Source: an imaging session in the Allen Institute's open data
# A grating that quiets visual cortex until the mouse moves

A full-screen, high-contrast moving grating is a standard way to excite visual cortex. In this mouse it did the opposite about half the time. While the animal stood still, average activity in two visual areas was roughly 40% lower during a grating than during a blank grey screen. While it ran, the same gratings raised activity by a similar fraction. The cortex reported the direction of motion accurately in both states.

The session was designed to ask whether cortex notices when a repeated sequence is broken. Mostly it did not. The neurons followed what was on the screen, what had just been there, and whether the body was moving. One cell in seven was more active with nothing on the screen than with any full-screen moving grating. These cells explain much of both the quieting and the apparent response to a missing stimulus.

## The circuit and the experiment

Primary visual cortex (V1) receives the eye's signals through the thalamus and exchanges them with its neighbour, the lateromedial area (LM). In both areas, excitatory cells that prefer particular edges and motions are held in check by local inhibitory cells.

A 14-week-old male mouse watched a screen for 74 minutes, head-fixed on a running disc, with no task. Its excitatory and inhibitory neurons alike made the calcium indicator jGCaMP8s, confined to cell bodies, so the two classes cannot be told apart. A two-photon microscope followed 710 cells in V1 and 719 in LM about 9.5 times a second. Each area was sampled at four depths from about 65 to 400 µm, roughly layer 1 to upper layer 5. Activity is given as fluorescence above baseline (ΔF/F) or, where stated, as firing inferred from it.

The mouse saw isolated 0.37 s gratings in 14 directions before and after 28 minutes of a repeating sequence. Then came gratings in rapid random order, gratings with irregular gaps, a continuously moving grating, a noise movie and small patches. Grey means the pauses between gratings, rarely longer than 1.5 s. The mouse ran for 47% of the session, at a median 61 cm/s, and stood still for 46%, alternating in every block.

## Movement reverses the net response to a large grating

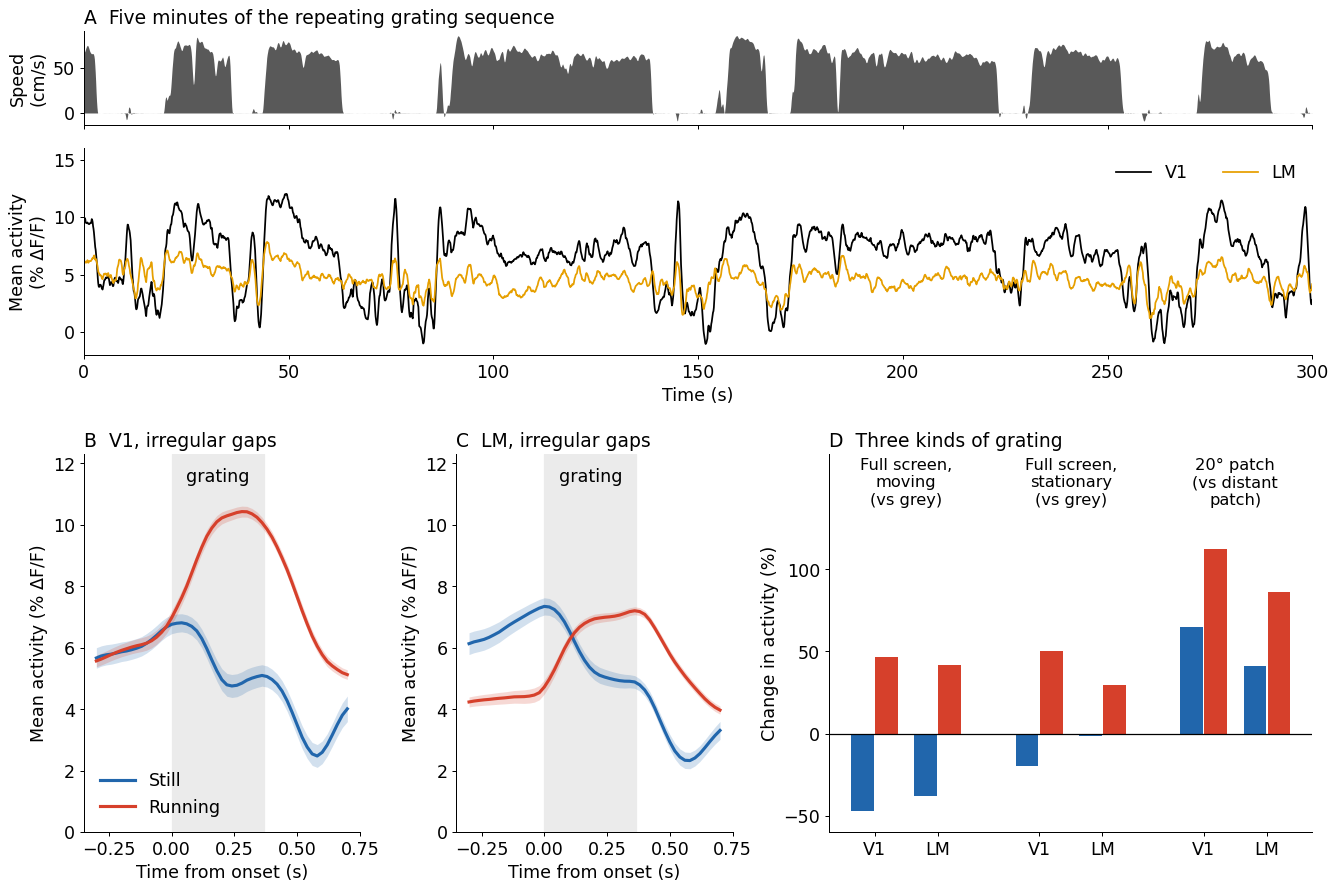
In the still mouse, gratings held mean activity 46% below its grey-screen level in V1 (3.3% against 6.1% ΔF/F) and 38% below in LM. In the running mouse they lifted it by 48% in V1 and 43% in LM (panel D). All 14 directions raised activity during running, and all lowered it at rest except one that left V1 unchanged. Inferred firing agreed, falling 34% in V1 and 39% in LM at rest and rising 48% and 23% during running. The reversal was present before and after the sequence, and again in the block with irregular gaps, where the fall was only 20–30% (panels B and C). It was absent in the rapid stream, whose brief blanks caught the dip that follows a grating (see below).

On a grey screen, running left V1 essentially unchanged and lowered LM by about 20%. Movement therefore changed how the circuit answered a pattern, without simply adding activity. The brain does shift slightly when a mouse runs, but a shift cannot explain a difference between grating and grey within one state. The reversal also showed in the cells' raw fluorescence and in the tissue between them.

Small stimuli behaved differently. Even at rest, a 20° patch on the part of the screen these cells watched raised activity by about 60% in V1 and 40% in LM, although the comparison here was a distant patch and not grey.

One candidate mechanism is surround suppression. Other work shows that large gratings recruit somatostatin-expressing inhibitory cells (Adesnik et al., 2012), and that running weakens surround suppression (Ayaz et al., 2013). But the patches also had finer, faster stripes and lower contrast, and size alone was not enough. At rest, a stationary full-screen grating lowered V1 by only 20%, which was not significant, and left LM unchanged. The motion of the stripes is part of what quiets the cortex.

## A quiet cortex still carries a sharp message

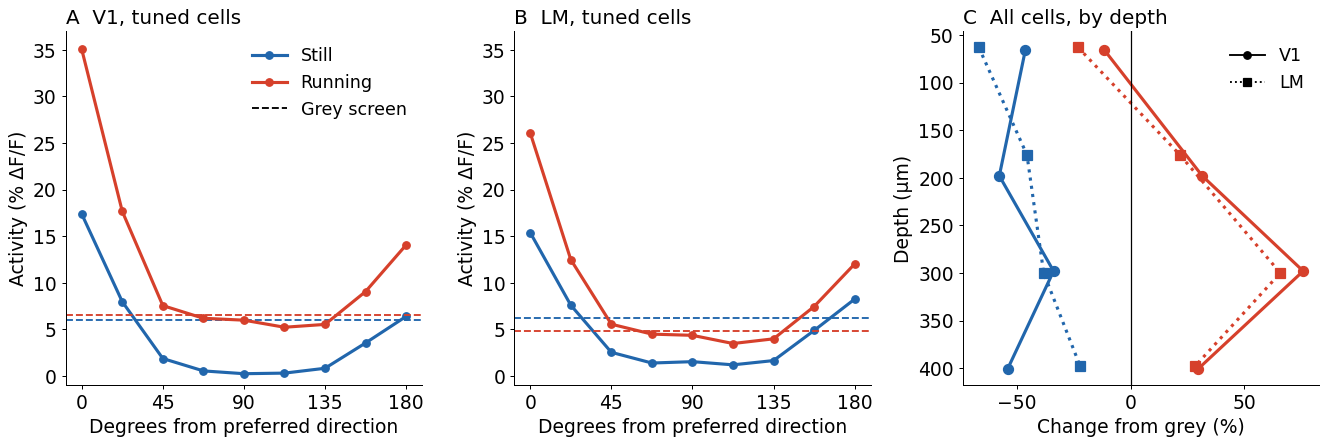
Most cells (87%) distinguished among grating directions. At rest, the average tuned V1 cell reached 17% ΔF/F for its preferred direction, measured on trials not used to choose that direction. It sat at 6% on grey and fell to 0.2% for motion at right angles (panel A). Only a few directions excite the typical cell, and most suppress it.

Running did two things. It doubled activity at the preferred direction, to 35%, and it lifted activity at right angles back to the grey level. LM behaved similarly (panel B). Inferred firing suggests that the suppression weakened without vanishing: firing at right angles was about a quarter of the grey level at rest and about 60% of it during running.

The resting cortex was well informed. Some 700 cells from either area identified which of 14 directions had been shown on at least 97% of held-out trials, where chance is 7%. Running helped small groups of cells. Fifty V1 cells were right on 62% of trials at rest and 84% during running, and fifty LM cells on 53% and 80%. Broad inhibition probably lets only the best-matched cells through at rest, and movement lets those cells stand further above the noise.

## The switch is fast, and V1 feels it more than LM

When a run began, V1 activity rose from 2.7% to 9.1% ΔF/F within half a second. Within half a second of a stop it had fallen from 8.5% to 4.0%. By then the pupil, the usual gauge of arousal, had narrowed by only 1%, and it went on narrowing for several seconds. At matched pupil sizes, V1 was still twice as active during gratings when the mouse ran.

Speed hardly mattered. During the sequence, 67 brief shuffles of the feet took V1 to 8.4% ΔF/F, against 8.9% for full running and 2.7% for stillness. They are the narrow spikes between runs in the first figure. V1 seems to register that the animal is moving much more than how fast.

Over the whole session, running raised inferred firing by 60% in V1 but only 18% in LM, and V1 led in every block. Running significantly raised 59% of V1 cells and lowered 25%. In LM it raised 44% and lowered 28%. Yet the tuned part of the response, the gap between preferred and right-angle directions, grew about equally: 1.7-fold in V1 and 1.6-fold in LM. LM thus gained nearly as much signal with much less change in total activity.

Weaker or even negative running effects in higher visual areas are known (Christensen and Pillow, 2022). So is the activation during running of VIP cells, inhibitory neurons that inhibit other inhibitory neurons (Fu et al., 2014). A fast movement-linked input acting through such cells, or through the thalamus, would fit these timings. Because the pupil is sluggish, a fast form of arousal would fit too.

## The end of a grating leaves a brief hole

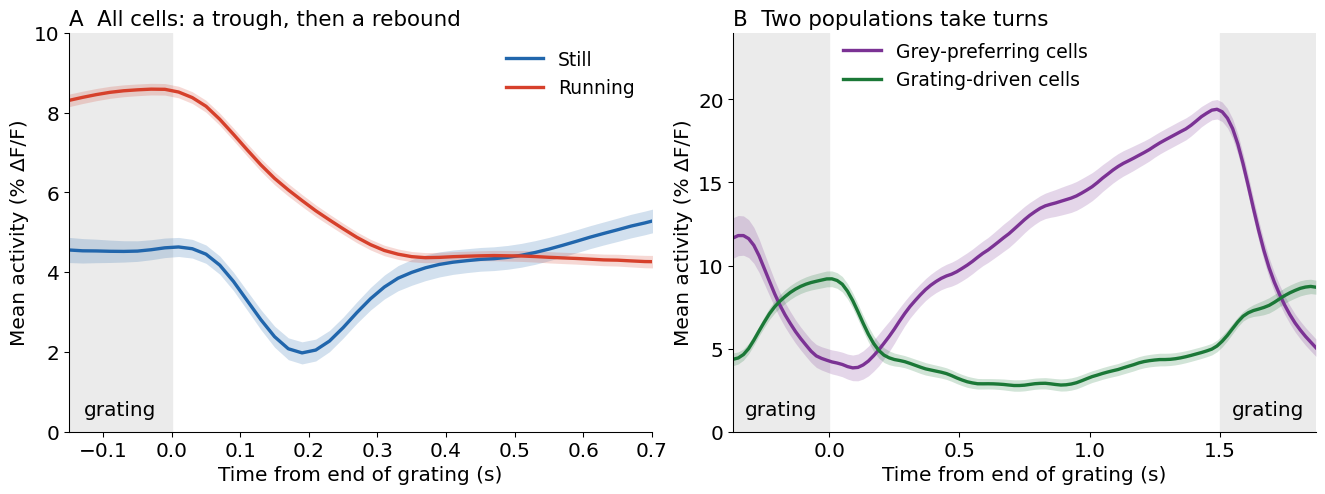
At rest, removing a grating did not release the cortex at once. Activity first fell further, from 4.6% to 2.1% ΔF/F, reaching bottom 0.2 s after the screen turned grey. It was back at 4.2% by 0.4 s (panel A). The fall occurred on 89% of 80 trials. Even cells that preferred roughly perpendicular gratings dipped, so it was more than the fading of a response. Its depth varied together in V1 and LM (correlation 0.80), but the resting areas fluctuated together almost as closely at other moments (0.73).

During running, activity simply slid down to its grey level. A rebound followed on 76% of still trials but only 10% of running trials. The state dependence was not absolute, since the end of a stationary grating produced a trough and partial rebound during running as well.

Visual stimuli can set off 3–5 Hz waves in mouse V1 that reduce its responsiveness (Einstein et al., 2017), and such waves involve the thalamus and depend on waking state (Nestvogel and McCormick, 2022). The trough may be a single beat of that rhythm. This is a guess, because the imaging was too slow to resolve the rhythm well.

## One cell in seven prefers an empty screen

In all, 215 cells were significantly more active on grey than on gratings, with grey beating even their best direction. They made up 14% of V1 and 16% of LM and occurred at every depth. A separate 51% of cells were clearly excited by at least one direction.

The two groups took turns (panel B above). In trials not used to identify them, the grey-preferring cells began to recover about 0.2 s after a grating ended. They climbed from 4% to 19% ΔF/F over 1.5 s of grey, and the next grating cut them back to 5%. Their inferred firing levelled off after about half a second and then held, so part of the long climb probably reflects accumulating calcium. They behave like steadily active cells released from inhibition.

This minority supplied three quarters of the net fall that a grating caused at rest. The remaining cells nearly broke even, with excitation in some offsetting suppression in others. Running spared the grey-preferring cells only a little: a grating cost them 8.9 points of ΔF/F, against 11.5 at rest. The reversal came mainly from the other cells, whose mean response went from −0.7 to +4.8 points.

Grey-preferring cells are fully visual, and 95% followed the noise movie reliably. VIP cells are known to be suppressed by high-contrast gratings, and many upper-layer excitatory cells prefer low contrast (Millman et al., 2020). At 15% of the sample this group is too large to be VIP cells alone, so it probably includes many excitatory cells.

## A broken sequence is mostly reported as what it is

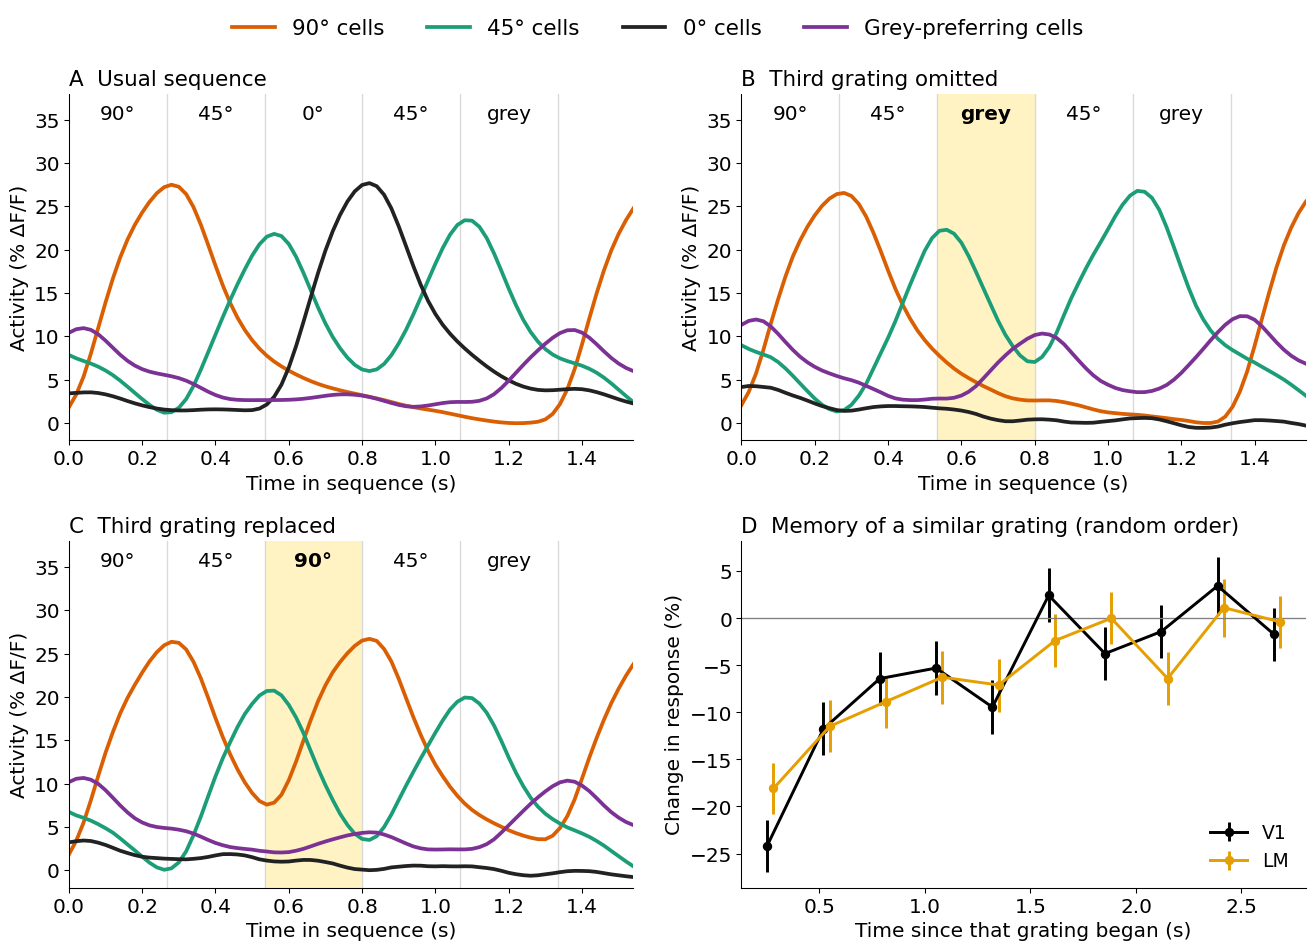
The sequence ran 90°, 45°, 0°, 45°, grey, with 0.27 s per item, 1,248 times. Each group of cells answered its own item in turn (panel A). In 11% of repeats the third item was replaced by grey, a 90° grating, a 45° grating or a stripeless field, 35 times each.

When the third grating was omitted, total inferred firing fell by about 30%, but the grey-preferring cells tripled theirs (panel B). That looks like surprise, but they fired just as much to the scheduled grey that ended every sequence. The ratio of unexpected to expected grey was 0.98 (95% interval 0.84–1.14). Of 189 cells that fired more to the omission than to the usual grating, only 9 also exceeded their responses to scheduled and to randomly occurring grey. Nor did the cortex fill in the missing item: cells tuned to 0° gave 5% of their usual firing.

A misplaced 90° grating (panel C) drove the 90° cells no harder than the same grating in the later random stream. The ratio was 0.88 in inferred firing and 0.97 in fluorescence. A misplaced 45° grating made three in a row, and the 45° cells kept firing at roughly their random-stream level.

Two results lean the other way. Forty cells (2.8%) fired more to the misplaced 90° grating than in every comparison condition, against 15 that fired less. And during running, LM as a whole fired 15% more to it than to the randomly ordered version. That rests on 17 trials, was weaker in V1 and was absent at rest, so it is only a hint.

The stripeless field recruited 98 cells beyond their responses to grey and to the usual grating. It also constricted the pupil, so it was probably a flash of brightness, and its effect cannot be credited to surprise.

After four days of training on a sequence, others have found extra V1 activity when an expected item failed to arrive, though not for substitutions (Knudstrup et al., 2024, a preprint). Half an hour of passive viewing may be too little to build such a prediction.

## The circuit mainly remembers the last grating

Recent history did matter. In the random stream, a cell's inferred firing to its preferred grating fell by 24% in V1 and 18% in LM if the previous grating had moved within 22.5° of the same direction (panel D). The loss was about 12% with one item in between and essentially gone by 1.6 s. Fluorescence, allowing for lingering calcium, confirmed the first loss but put the later ones at only about 5%. Adaptation of recently used synapses or cells is the probable cause.

Constant repetition cost little. The 45° cells were called on twice per cycle, yet measured against a fixed baseline they still gave 90–95% of their random-stream response. The 0° and 90° cells, called on once per cycle, gave about 110%. The small 45° deficit did not deepen over the block.

The sequence left no clear lasting mark. Responses to isolated gratings were larger afterwards, 1.3-fold during running and 1.7-fold at rest, but the pupil was also about 10% wider. The three rehearsed directions grew less than the others during running, though not significantly, and no less at rest.

Leaving the sequence caused no surge of activity, although the mouse happened to stop at that moment. When the noise movie began, mean activity jumped from 7% to 19% ΔF/F for two seconds and lost most of that gain within 30 s. The session's very first gratings drove nearly as much (17%). Each transition happened only once, but a new kind of pattern, reaching unadapted cells, seems to count for more than a new order.

## Almost no cell is indifferent, except near the surface

Gratings clearly excited only half the cells, yet 92% responded repeatably to the movie and 59% were sensitive to where a patch appeared. Just 44 cells (3%) showed no response to isolated gratings, patches or the movie. Only 14 also failed to follow the sequence.

Twenty-six of the 44 lay at about 65 µm, a depth that held only 92 cells. Unresponsive cells made up 28% of that layer and 1% of the deeper tissue. Their signals stood less than half as far above the noise as those of other cells, so some may be responsive but too faint to show it.

The shallowest cells were also the only group whose fluorescence gratings failed to raise during running (second figure, panel C). It stayed 19% below grey, which was not significant, and their inferred firing 42% below, which was. At 300 µm the same gratings raised fluorescence by 76% in V1 and 66% in LM. Layer 1 is known to contain almost only inhibitory neurons and to receive much long-range input. Its unresponsive cells may follow other brain regions more than the screen, although some could belong to the top of layer 2.

## What this adds up to

These measurements come from one mouse, an unusually keen runner, on one day, at one site per area, and only from cells active enough to be found. Within those limits, a grey pause is an active condition for V1 and LM, with its own busy population. A large moving pattern suppresses that population and selects a small, well-tuned one. Whether the exchange lowers or raises total activity depends on whether the animal is moving. When the pattern unexpectedly disappears, the exchange runs backwards, and this alone can look like a response to surprise.

